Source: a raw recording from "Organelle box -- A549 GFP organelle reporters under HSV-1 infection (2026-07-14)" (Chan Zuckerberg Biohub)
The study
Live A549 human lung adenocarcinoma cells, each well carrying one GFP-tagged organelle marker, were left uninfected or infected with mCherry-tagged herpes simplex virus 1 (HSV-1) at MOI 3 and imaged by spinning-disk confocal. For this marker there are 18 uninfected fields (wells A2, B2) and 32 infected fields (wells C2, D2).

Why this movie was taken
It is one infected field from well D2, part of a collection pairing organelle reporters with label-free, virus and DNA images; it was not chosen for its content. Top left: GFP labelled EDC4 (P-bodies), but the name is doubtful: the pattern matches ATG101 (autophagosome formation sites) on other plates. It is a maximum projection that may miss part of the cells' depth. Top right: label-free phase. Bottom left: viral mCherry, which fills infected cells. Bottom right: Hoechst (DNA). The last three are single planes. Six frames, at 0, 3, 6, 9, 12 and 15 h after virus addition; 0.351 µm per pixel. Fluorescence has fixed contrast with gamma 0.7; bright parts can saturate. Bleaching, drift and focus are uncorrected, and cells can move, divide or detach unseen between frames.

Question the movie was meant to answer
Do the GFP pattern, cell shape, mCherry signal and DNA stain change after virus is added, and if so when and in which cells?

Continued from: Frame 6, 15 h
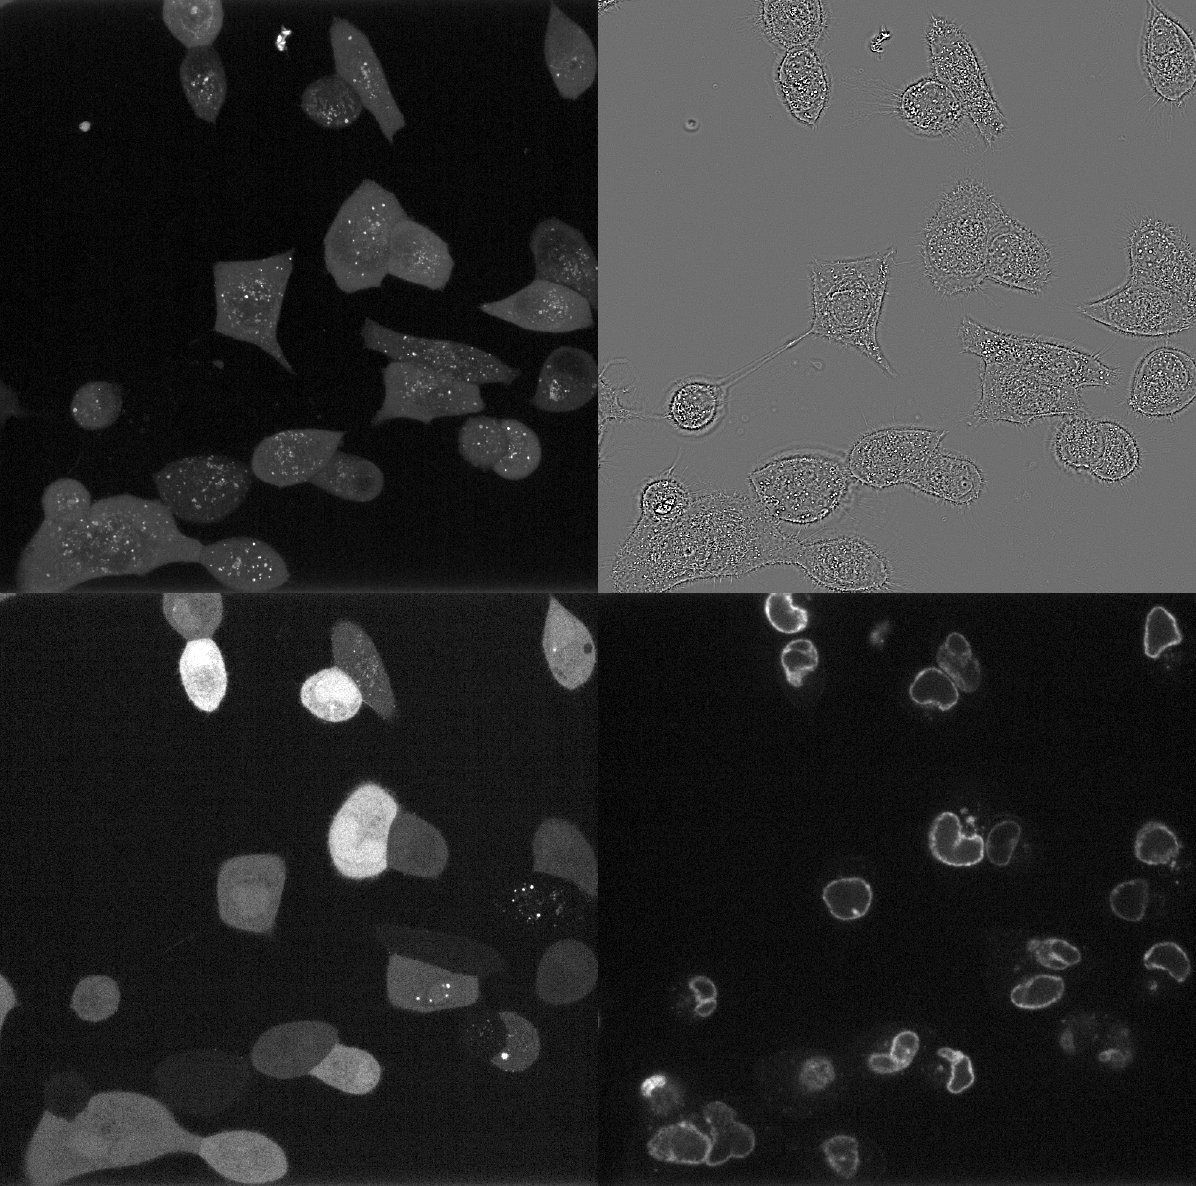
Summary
HSV-1 replicates in the nucleus and redirects the host cell to make viral products. At 0 h these A549 cells were spread in islands, with textured chromatin, no detectable mCherry, and GFP puncta often clustered beside the nucleus. By 3 h many had contracted and separated, still without mCherry; cell cover fell from 55% to 38%, then to about 25% by 9 h. Uninfected fields instead filled to about 90% and kept dividing, so contraction goes with virus exposure. At 6 h about six cells expressed faint mCherry. Expression rose and spread to about eight clear cells at 9 h, most at 12 h and nearly all at 15 h, probably through differences in virus dose, infection speed and perhaps cell-to-cell spread. In parallel, chromatin thinned to rims or crescents around dark interiors, consistent with replication compartments displacing it; some cells rimmed before mCherry was detectable. By 12 h mCherry was concentrated over the nucleus in the strongest expresser. Cells variously rounded, elongated and re-spread, but no lysis was visible. GFP puncta persisted, although juxtanuclear clusters loosened, the GFP-poor nucleus faded and the cytosolic signal dimmed.

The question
This movie, read with two uninfected and two other infected fields, answers mostly yes. mCherry is clear: absent at 0 and 3 h, detectable in a minority from 6 h, and nearly universal by 15 h. Chromatin margination accompanies it in many positive cells and is uncommon in uninfected ones, but it is not an exact proxy: some cells rim while mCherry is faint or undetected, and one faintly positive cell at 15 h keeps textured chromatin. Contraction starts by 3 h here, before mCherry, and tracks it poorly from cell to cell; all three infected fields contract and neither uninfected field does. GFP puncta keep their number per cell area but lose their juxtanuclear clustering in all three infected fields, in mCherry-positive and some still-negative cells; uninfected cells keep it, so bleaching or imaging stress does not explain it. Nuclear exclusion of GFP fades with infection too, though cell thickening in the projection may contribute. Cytosolic dimming is not clearly viral: it is about a third here, about a fifth in uninfected fields and almost nil in one infected field. An effect of the inoculum other than infection remains possible, and the marker's identity stays unresolved.

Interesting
1. One tapered right-hand cell holds mCherry puncta with little diffuse signal at 12 and 15 h, yet its chromatin is rimmed. It could have taken up virus or debris while its own infection was stalled or expressed little mCherry. Low confidence; stain for ICP4, ICP8, capsids and lysosomes.

2. The diamond-shaped cell's GFP formed a perinuclear mesh at 12 h and was punctate again at 15 h. The change is clear but occurs in one cell; transient recruitment to remodelled membranes is a guess. Image every few minutes with ER, Golgi and LC3 markers, after confirming the GFP fusion by sequencing.

3. Contacting cells turn positive late: the central pair's second member is negative at 9 h and faint at 12 h, as is the round cell that phase shows still joined to the diamond-shaped cell by a thin thread. Spread through contacts is possible, but delayed primary infection fits equally. Low confidence; add neutralising antibody after adsorption, or mix two virus colours.

4. In that second member, the GFP-poor nucleus filled in, the juxtanuclear cluster scattered and chromatin rimmed between 9 and 12 h, as mCherry appeared. Nuclear entry of the fusion is plausible but the projection cannot prove it. Moderate confidence that the GFP pattern changes with infection; check single GFP planes through the nucleus.

